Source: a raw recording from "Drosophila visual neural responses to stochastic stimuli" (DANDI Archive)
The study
The authors alter ion channel expression in single cell types of the fly's motion-detection circuit and ask how the timing of excitatory and inhibitory inputs relates to the speed tuning of motion detection. Mi1 is a medulla neuron giving excitatory input to T4, the direction-selective cells for light edges.

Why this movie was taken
It is one of many recordings, from control flies and flies with manipulated channels, collected to measure visual responses of identified neurons. It was not chosen for what it shows and may be uneventful. This female fly carries RNAi against the sodium channel para in Mi1. Mi1 neurons in the optic lobe of the living fly express GCaMP6f (brighter when calcium rises), imaged by two-photon microscopy at 930 nm. One grey fluorescence panel. The clip runs 0 to 59.69 s from its own start, 195 frames about 0.31 s apart, each averaging 4 raw frames (13 Hz assumed; the series header says 3 Hz). Visual stimuli were used in the session, but what was shown during the clip is not stored. Frames appear already motion-corrected, so jumps and black margins can occur; 5 strongly shifted raw frames were moved back. Smoothing 1 px, fixed contrast, scale not recorded, orientation uncertain. Horizontal stripes or uniform flicker are probably stray stimulus light.

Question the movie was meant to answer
Does Mi1 fluorescence change over the minute and, if so, where, when, and together or separately across the field?

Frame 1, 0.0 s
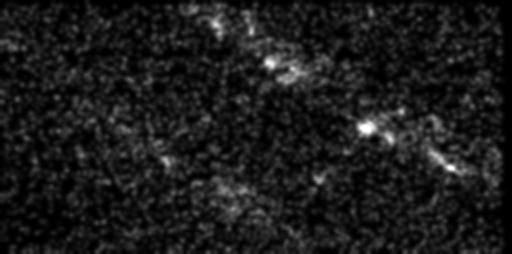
Mi1 is a columnar neuron, repeated about once per visual column across the medulla, so neighbouring Mi1 cells view neighbouring points in space. Work elsewhere shows that photoreceptors drive L1, whose glutamate inhibits Mi1. Brightening hyperpolarises L1, and relief from that inhibition helps Mi1 depolarise; other routes contribute too, because Mi1 keeps its light response when its own glutamate-gated chloride channel GluClα is lost (PMC6845231). Calcium then enters Mi1 terminals, and acetylcholine excites T4 dendrites in layer M10. T4 compares this input with differently timed neighbouring inputs to compute direction, so Mi1 kinetics help set which speeds it prefers. Mi1 is thought to signal largely with graded voltage, but para sodium current could amplify or sharpen it. RNAi against para tests that contribution, with GCaMP6f reporting the resulting calcium.

At the start, most of the labelled tissue sits near the detection limit, as expected for GCaMP6f, which is dim at low calcium. Signal is confined to a broken oblique row of compact spots and short segments, probably Mi1 arbors or terminals in one medulla layer, with a fainter, diffuse patch away from it that may belong to another layer. The brightest spot could hold more calcium, more indicator or more in-focus neurite; one frame cannot separate these. The test is whether spots later brighten together or column by column.

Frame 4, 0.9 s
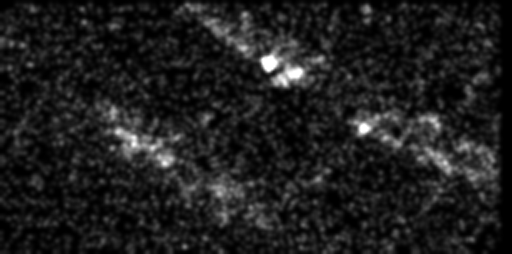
Mi1 calcium may have risen in two layers at once. Within about 0.3 s, a second row of arbors emerges from near darkness, parallel to the first, while the compact spots in the first row also brighten. The earlier faint patch now looks like part of this second row, which supports the two-layer reading. Each Mi1 cell is known to arborise at several medulla depths, so depolarisation could spread along its neurite and open calcium channels in both layers, even with para reduced. GCaMP6f is fast enough to report such a rise.

The later changes are not uniform. The second row stays visible through 0.9 s and its main stretch is still gaining, as are the bright paired spots in the first row, whereas the strongest spot farther along that row peaks near 0.3 s and has lost over a quarter of its signal by 0.9 s. Segments beyond it lose nearly half. Separate columns could be following different local inputs. Segments also appear to change shape, but photon noise alone redraws arbors this dim, so their form is weak evidence for a focal shift; one remains possible, and a repeat at steady focus would favour calcium.

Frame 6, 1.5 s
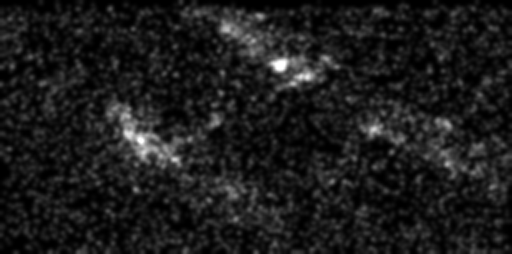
Mi1 calcium may be falling back in part of the field while other arbors hold theirs. Along the first row, the spots farthest from the persistent bright pair weaken over both steps, and one of the pair fades from a compact spot to a dimmer, streaky segment. Its partner stays fairly bright, as does the strongest stretch of the second row, whose arbors keep their signal as the rest of that row fades. A decline over about 0.6 s fits calcium being pumped out and GCaMP6f releasing it after input weakens, so columns could be losing excitation at different times.

The tissue also moves: both rows slide sideways together by about half a spot's width. Sideways movement should not dim some arbors while sparing others, and the small outline changes are no larger than photon noise would give, so they do not show a slide through focus, although a tilt is not excluded. The persistent spot may simply be a thicker or indicator-rich neurite, so its steadiness is not evidence of sustained activity. These frames cannot isolate an effect of para knockdown.

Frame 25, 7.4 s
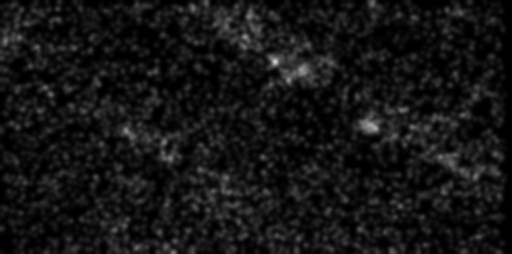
Mi1 signal falls, rebounds and falls again in both layers, rather than declining in stages. The main stretch of the second row loses more than half its signal by 2.5 s, climbs back by 5.2 s almost to its opening level, then sinks to about a third of that by 7.1-7.4 s. GCaMP6f clears in well under a few seconds in other neurons, so slow clearance cannot produce this course; calcium entry probably waned and returned, unless the tissue moved briefly in depth.

The first row follows much the same course. Its persistent spot, from here called the leading spot, and the isolated spot farther along are weak near 4.3 s, when the second row also dips, and strong together at 5.2 s. Shared depolarisation in two arbor levels of the same Mi1 cells would move the rows in this way. The sizes differ: at 5.2 s the second row's main stretch is nearly back to its opening brightness, whereas the isolated spot reaches only about half of its own. Columns with unequal input could do that. The leading spot brightens once more at 6.8 s before both rows weaken by 7.4 s. These recoveries argue against simple bleaching, while focal movement common to both rows remains possible.

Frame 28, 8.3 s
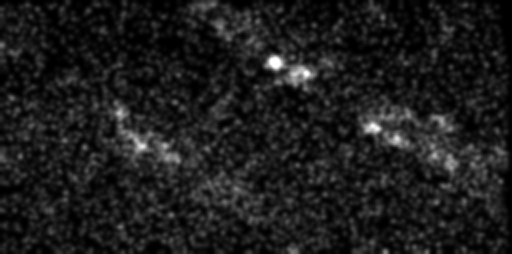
Mi1 calcium may be recovering in both layers after a brief low. The second row, nearly lost at 7.4 s, reappears by 7.7 s in the same step that the leading first-row spot becomes compact and doubles in strength, and both remain raised at 8.3 s. The leading spot thereby regains the level it held at 6.8 s, so this is the end of a dip lasting well under a second more than a new event on the scale of the opening one. A fast, joint recovery fits depolarisation opening calcium channels in both arbors of the same cells. The second row's earlier fading was reversible, which argues against bleaching or permanent drift.

Within the rows, timing differs. The first-row partner spot, the isolated spot and the segments beyond it strengthen mainly by 8.3 s. Columns receiving input at different moments could do this. The joint recovery weakens tilt as the explanation here, although the whole plane returning to focus would also brighten both rows. Without stimulus timing, a visual response cannot be assigned.

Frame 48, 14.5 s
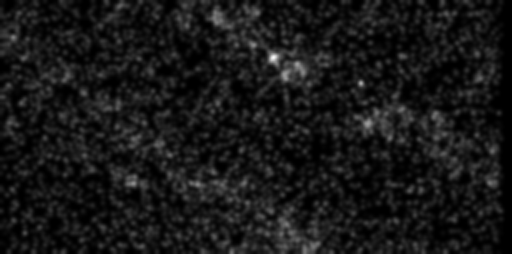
Mi1 signal crests in both layers at about 8.6-9.2 s and then sinks to a low by 13-14.5 s, with a change of depth on the way. At 8.9 s arbors in the far stretch of the second row and the segments beyond the isolated spot are at their strongest. Between 9.2 and 9.5 s, a small spot appears beside the second row, together with a diffuse patch beyond its far end, while the leading spot and the second row's main stretch lose almost half their signal. Both new structures then stay to 14.5 s. Tissue settling at another depth explains that step best, so the sudden loss need not be calcium falling.

The slower decline that follows is not in step across columns. The leading spot partly recovers at 9.8 s and then fades unevenly, its later small recoveries barely exceeding noise, whereas the isolated spot is still strong at 10.8 s before losing more than half by 14.5 s. As the new depth appears to hold, this fade fits input weakening and Mi1 calcium being cleared, perhaps at different times in different columns. The partner looks ring-like in single frames, but photon noise can produce that, so it need not show neurites moving. No field-wide pulse is evident after 9.2 s.

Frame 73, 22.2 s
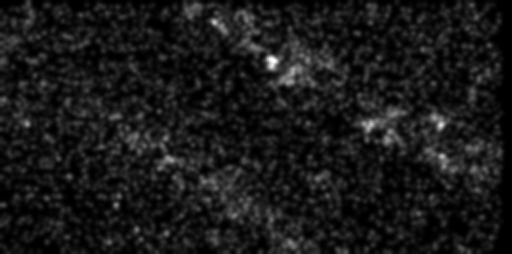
Mi1 calcium probably rises again in both layers. Between 14.5 and 15.7 s, the second row's main stretch goes from barely visible to a distinct band, while the leading first-row spot and the isolated spot nearly double. The small spot beside the second row and the diffuse patch beyond its end change little, so a change of depth explains this rise less well than depolarisation. All three arbors sag at about 16.6-17.2 s and then strengthen to a broader crest at about 17.5-19.7 s. Earlier crests lay near 0.6 and 8.6-9.2 s, so they recur roughly every 8 to 10 s, which could reflect a repeated stimulus; three without stimulus timing cannot show it.

The arbors then separate modestly. The leading spot peaks at 18.5 s, the isolated spot at 17.5 s and again at 20.9 s, and the second row fades gradually after 19.7 s, so columns may receive partly different input. Between 21.2 and 22.2 s the small spot and the diffuse patch are lost, as if the tissue had returned to its earlier depth. The leading spot hardly changes across this step, which suggests that it extends some way in depth and that its slow rises and falls are not simply focus.

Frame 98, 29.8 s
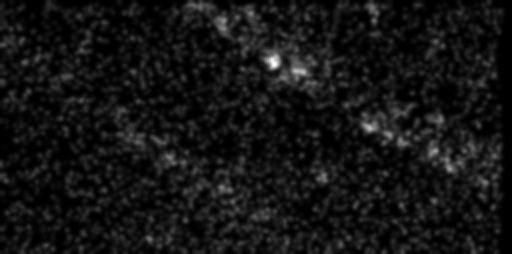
Mi1 calcium probably falls across both layers and then rises again. The leading first-row spot, its partner and the isolated spot lose strength together from 23.4 s, are about half as bright by 24.0-24.6 s, and remain weak to 26.2 s. At 27.1 s both rows brighten, most sharply in the leading spot and in the far stretch of the second row, which triples in one step. No new structure marks a change of depth during this fall and rise, so waning and returning depolarisation shared by both arbor levels fits best, though smaller focal movement is not excluded.

The crest then lasts about 2 s. The leading and isolated spots peak again at 28.9 s, and the second row, though fluctuating, is still raised at 29.2 s. Both rows weaken at 29.5-29.8 s; the second row almost disappears while the leading spot keeps most of its strength, so the layers differ in how far they fall more than in when. Calcium entry or clearance may differ between layers, or the second row may simply lie nearer the detection limit.

The low near 24 s follows that near 14 s by about 10 s, as this crest follows the last, so a repeat of about 10 s is plausible.

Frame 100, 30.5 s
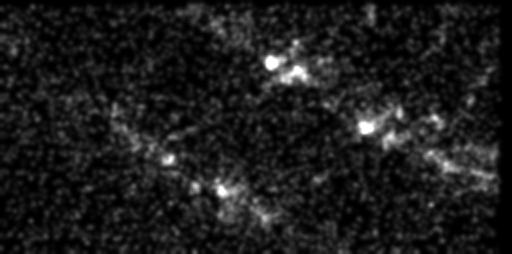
Mi1 calcium probably climbs again, and the order of brightening follows position along the rows more than layer. By 30.2 s the isolated spot has more than doubled, the leading spot and the segment beyond the isolated spot are brighter, and the far stretch of the second row has more than doubled in the same step. By 30.5 s the main stretch of the second row and the first-row partner have strengthened too. Voltage should spread along a Mi1 neurite in milliseconds, so arbors of the same cells in two layers should start together, as the far stretch and the first row do here. The late main stretch may belong to neighbouring columns whose input arrived later, or its calcium may build more slowly.

The preceding low lasted only about 0.6 s, and the leading spot never lost more than about a third, so this is better read as a strengthening of the crest that began near 27 s than as a separate event. It does not count against a repeat of about 10 s. Fine processes emerge beside the isolated spot and at the row's far end, as rising calcium could make thin branches detectable; a small return of focus could do the same.

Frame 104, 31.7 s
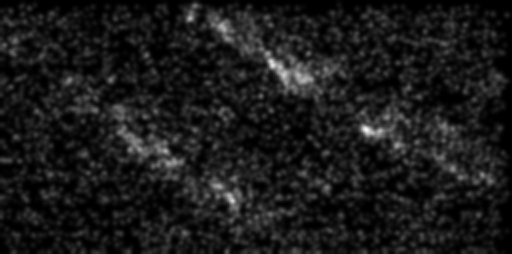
Mi1 calcium probably begins to fall here, while the tissue also slides sideways. The rise first holds: the leading spot, its partner and the isolated spot stay bright through 31.1 s, as do the compact arbors in the second row's far stretch. By 31.4 s the isolated spot, the segments beyond it and that far stretch have weakened, yet the second row's main stretch is at its brightest of this crest and falls only at 31.7 s. Columns losing input at slightly different times could do this.

At 31.7 s the leading spot has given way to an oblique streak and the second row to diffuse segments. Arbors in both rows lengthen in the same direction, and the rows were already displaced at 31.4 s, as expected if the tissue slid within the plane while the frame was averaged. The small spot that earlier marked another depth does not appear, so neurites at a new depth need not be invoked. Taken over the whole streak, the leading pair loses about a quarter of its signal in this last step, less than its peak suggests. A real decline over 0.6 s therefore remains, which calcium clearance and GCaMP6f decay could produce.

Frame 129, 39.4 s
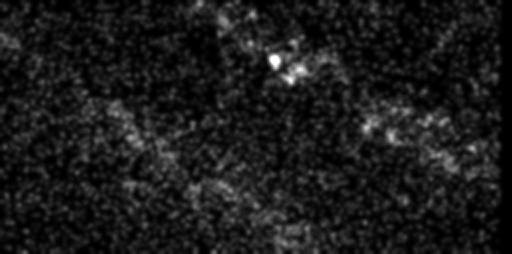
Mi1 calcium probably reaches a low and then climbs again in steps. At 32.0 s the leading spot is compact again, displaced by nearly its own width, which confirms that sideways movement had smeared it. Both rows then weaken to a low at about 33.2-34.2 s. The main return is abrupt: between 34.8 and 35.1 s the leading spot nearly doubles, the second row's main stretch doubles and its far stretch triples. Shared depolarisation fits so fast a joint rise, with no sign of a new depth at that moment.

Both rows sag again at 35.7-36.3 s, just as the small spot beside the second row and the diffuse patch beyond its end reappear. The tissue has probably stepped back to the depth it held from 9.5 to 21 s, so this sag may be partly movement. At that depth the leading spot is strong at 36.6 and 38.8 s and the isolated spot at 36.9 s, so Mi1 activity probably stays raised.

The arbors then part. By 39.4 s the isolated spot has faded by over a third from its peak, while the leading spot remains fairly bright and the second row is weak and diffuse. Differing column inputs could do this. This crest again falls about 10 s after the last.

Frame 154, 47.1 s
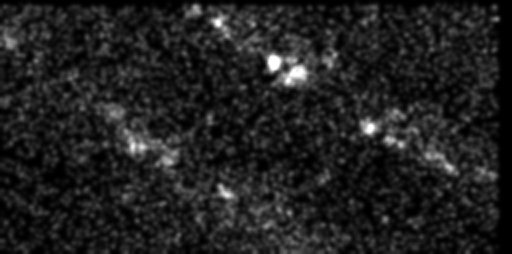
Mi1 columns first diverge, then sink to a low and rise together. At 40.3-40.6 s the leading spot loses about a quarter of its signal while the isolated spot doubles and the second row's far stretch strengthens; the second row's main stretch does not change. The small spot beside the second row still marks the same depth, so columns under different input explain this opposition better than a depth change, although a local tilt could contribute.

All arbors then weaken, unevenly. The leading spot stays compact at 43.1 s as its partner and the isolated spot fade, and by 44.0 s it has lost more than half its strength, about 10 s after the previous low. The first row climbs again from about 46 s, led by the leading spot, which is strong by 46.8 s while the second row is still weak. At 47.1 s the partner, the isolated spot and both stretches of the second row brighten together, the second row doubling in one step.

Shared depolarisation fits this rise, since the first row was already recovering and no new structure entered view, but sharper focus could add to the last step. Such strong late signal argues against lasting bleaching or declining cell health.

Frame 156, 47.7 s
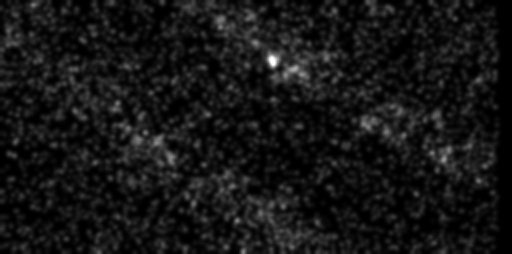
The bright state at 47.1 s is brief, and Mi1 calcium may be falling in both layers. Over two steps to 47.7 s, the partner, the isolated spot and both stretches of the second row each lose about half their signal, while the leading spot loses about a third and stays compact. The stray-light background also drops after 47.1 s, but the arbors fade relative to it as well. Calcium extrusion and GCaMP6f decay could dim arbors this quickly if input weakened, and the leading spot's column could be retaining more excitation than its neighbours.

The arbors look hazier as they dim, with the second row reduced to a weak, broad band. That is less telling than it seems: once the signal approaches the detection limit, photon noise breaks up compact outlines without any movement. The rows move only slightly, and no new structure enters to mark another depth. A passage through sharp focus remains possible, but these frames do not favour it over a short calcium rise.

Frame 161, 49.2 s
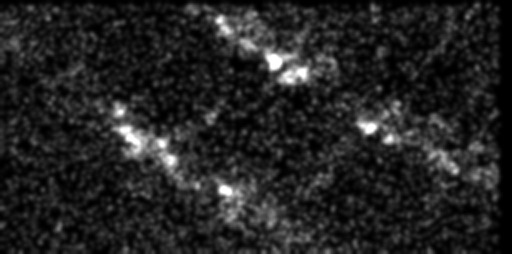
Mi1 calcium probably climbs in both layers to a crest at 49.2 s, about 10 s after the crest near 39 s. The first row rises first. The isolated spot nearly doubles by 48.3 s, the leading spot strengthens at every step from 48.0 s until it has doubled, and the segments beyond the isolated spot also double by 49.2 s. The leading spot's smear at 48.0 s coincides with a sideways slide of the tissue, and the isolated spot's broken look at 48.6 s is within photon noise, so neither shows that another depth was entered.

The second row's main stretch stays weak until 48.9 s, then more than doubles within 0.3 s, together with the row's far stretch. The leading spot was already compact and bright by then, so a shift of the whole plane explains this last step less well than depolarisation or local tilt. The first row also led at 46.8-47.1 s. Calcium channels in the second row's layer could need stronger depolarisation before they contribute, but that is a guess. The bright pattern's return about 2 s after 47.1 s shows that the intervening loss was reversible.

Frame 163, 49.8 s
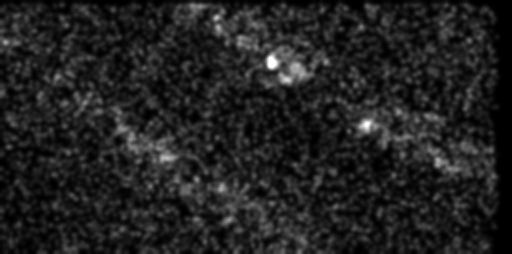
Mi1 arbors in both layers lose signal after the crest, but the second row loses more, so the layers part in amount. At 49.5 s the second-row arbors keep roughly the same arrangement but are dimmer and less compact, which fits calcium extrusion and GCaMP6f decay; by 49.8 s less than half of their signal is left, as a patchy band.

The first row declines more gently. The leading spot falls at both steps and its partner at the first, each by about 30% in all, while the isolated spot dims at 49.5 s and then holds. The partner looks ring-like at 49.8 s, but with so few photons a ring in one frame is not evidence that neurites moved. Either the first-row arbors clear calcium more slowly, or their columns keep more excitation; a slight tilt could also remove the second row sooner.

The second row stood out strongly in only one frame. GCaMP6f could follow so brief a rise, and since the first row brightened and dimmed around the same peak, passing focus is not required to explain it.

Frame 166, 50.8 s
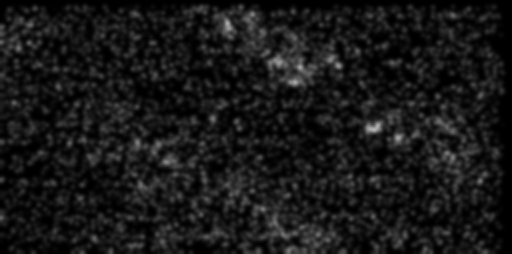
Mi1 signal now drops in both layers, ending the crest. The isolated spot dims first, by over a quarter at 50.2 s, while the leading spot and the second row ease only slightly. By 50.5 s the leading spot has lost half its signal within one frame, and its partner and the second row have each lost about 40% in the same step. All stay low at 50.8 s, when the second row is almost lost. The layers therefore end the crest together, after the second row's larger early loss at 49.5-49.8 s.

Such a step fits Mi1 excitation stopping suddenly in both arbor levels, with calcium extrusion and GCaMP6f decay following, although a one-frame halving is near the limit of what they allow. The isolated spot's earlier fall suggests that its column lost input sooner. A small shift of the tissue accompanies the step, so movement may add to it. The partner's scattered look and the second small spot beside the isolated spot at 50.8 s are within photon noise at this brightness and do not show that the arbors changed.

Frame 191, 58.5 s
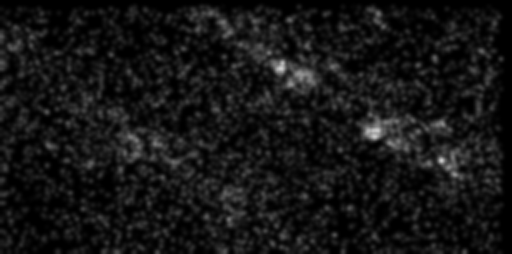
Mi1 calcium probably passes through a long low and then rises abruptly in both layers. Signal is weakest at 52.0 s, when the leading spot, the isolated spot and the second row are all near their minimum, and stays low to 54.8 s apart from small partial recoveries. During this low, after 53.2 s, the small spot beside the second row and the diffuse patch beyond its end disappear, so the tissue has probably returned to its original depth; the first row barely changes as it does so.

Between 54.8 and 55.1 s the leading spot, its partner and the isolated spot each double in one step, and the second row follows over the next two frames. The rise holds to a crest at about 56.3-56.9 s, when the second row forms a continuous band, and is already easing by 57.2 s. Depolarisation shared by both arbor levels fits a joint rise that comes more than a second after the depth change. The broad look of the arbors near the crest coincides with sideways movement, so it says little about calcium.

The leading spot and the second row are low at 57.8 s. By 58.5 s the isolated spot and the segment beyond it are bright again while the second row remains patchy, so columns may differ in input.

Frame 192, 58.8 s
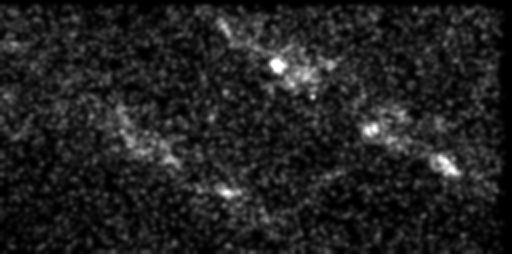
Mi1 arbors in both layers regain signal within one 0.3 s step, and a calcium rise is the likeliest cause. The leading spot and the segment beyond the isolated spot nearly double, the second row's main stretch doubles, its far stretch more than doubles with one compact spot, and the first-row partner gains almost half. Depolarisation reaching both arbor levels could do this, and GCaMP6f can rise this fast. The small spot that marked the other depth stays absent, so the whole plane need not have moved in depth, although the tissue still shifts slightly sideways.

The gain is uneven in one place: the isolated spot, already bright, hardly changes. Its apparent split into two points is within photon noise. A faint oblique process also shows between the rows. It recurs through the clip as a thin line running from the isolated spot toward the second row, so it is probably the neurite of a Mi1 cell crossing between two arbor layers, made easier to see when calcium is high.

The second row's quick return makes slow, layer-specific clearance a weaker explanation for its fading at 58.5 s.

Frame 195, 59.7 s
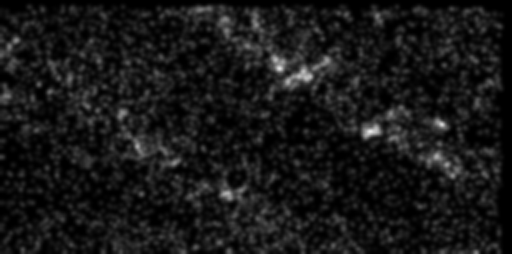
Mi1 calcium is probably falling in both layers as the clip ends, from a crest at 59.1 s that comes about 10 s after the one at 49.2 s. At 59.1 s the leading spot and the isolated spot are strong and the second row holds several compact arbors. By 59.4 s the second row's main stretch, the partner and the isolated spot have dimmed, and by 59.7 s the leading spot has lost about 40% and the second row is mostly faint strands. Calcium extrusion and GCaMP6f decay could dim both layers this fast. The partner's streaks and loops vary no more than photon noise would allow.

Over the minute, Mi1 fluorescence rises and falls about every 10 s in the leading pair, the isolated spot and its neighbours, and the second row's far stretch. The second row's main stretch and the first-row stretch before the leading spot follow each other instead, with little of that rhythm. Sideways shifts and the structures that mark depth do not follow it, so focus is a poor explanation. Groups of columns active in both layers fit better. A repeated stimulus is likely but unproven without its timing, and an effect of para knockdown cannot be judged here.

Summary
Mi1 cells repeat column by column and relay brightening to T4: when L1 inhibition lifts, helped by parallel inputs (PMC6845231), Mi1 depolarises and calcium enters its terminals. Here GCaMP6f reported two parallel rows of arbors joined by thin crossing neurites, probably two medulla layers of Mi1. Much of the field stayed near the detection limit. First-row arbors crested near 0.6, 8.6-9.2, 18, 27-31, 39, 49 and 59 s, with lows near 4, 14, 24, 33-34, 44 and 52-54 s: a cycle of about 10 s. The far stretch of the second row shared it. The second row's main stretch joined the strongest rises, including 0.3, 31 and 49.2 s, but rebounded strongly at 5.2 s and otherwise kept little of the rhythm. The tissue also moved. A small spot and a diffuse patch appeared together at 9.5-21 and 36-53 s, marking a second depth, and sideways sliding smeared the leading spot at 31.7 s. Bright signal to the end argues against severe bleaching. Without matched control responses, para's role cannot be judged.

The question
Yes, fluorescence changes, and part of the change is probably calcium. Where and when: the leading pair, the isolated spot with its neighbours, and the second row's far stretch rise and fall nearly together about every 10 s. Separately: the second row's main stretch and the first-row stretch before the leading spot follow each other more than they follow that cycle. The leading and isolated spots usually agree but oppose each other at 40.6 s. Depth steps and sideways shifts do not follow the cycle, so focus alone explains it poorly, though it adds to some steps, such as 9.5 s. Single-frame rings, splits and streaks are mostly within photon noise. A repeated visual stimulus is likely, since other flies in this dataset also show rises about 10 s apart, but it cannot be assigned without stimulus times.

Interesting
1. The 10 s cycle is confined to some columns, in both layers. These columns may view a stimulus that their neighbours do not. I am moderately confident of the cycle, which rests on about six repeats, and less of its cause. Aligning the trace to the stored stimulus, or recording in darkness, would test it.

2. Arbors pair across the rows: the second row's far stretch follows the first-row partner and isolated spot (correlation about 0.8), while the main stretch follows the first-row stretch before the leading spot (about 0.7) more than the isolated spot (about 0.4). Shared Mi1 cells would do this. Confidence is moderate, since local tissue tilt could also link nearby arbors. Labelling single Mi1 cells and imaging both layers as a volume would decide.

3. At 46.8-47.1 and 48.9-49.2 s the second row's main stretch jumped after the first row was already bright. Calcium entry there may need stronger depolarisation, or its columns may receive input later. Confidence is low, from two or three events. Voltage and calcium imaging in both layers of one cell, with a calcium-insensitive marker for movement, would separate these.

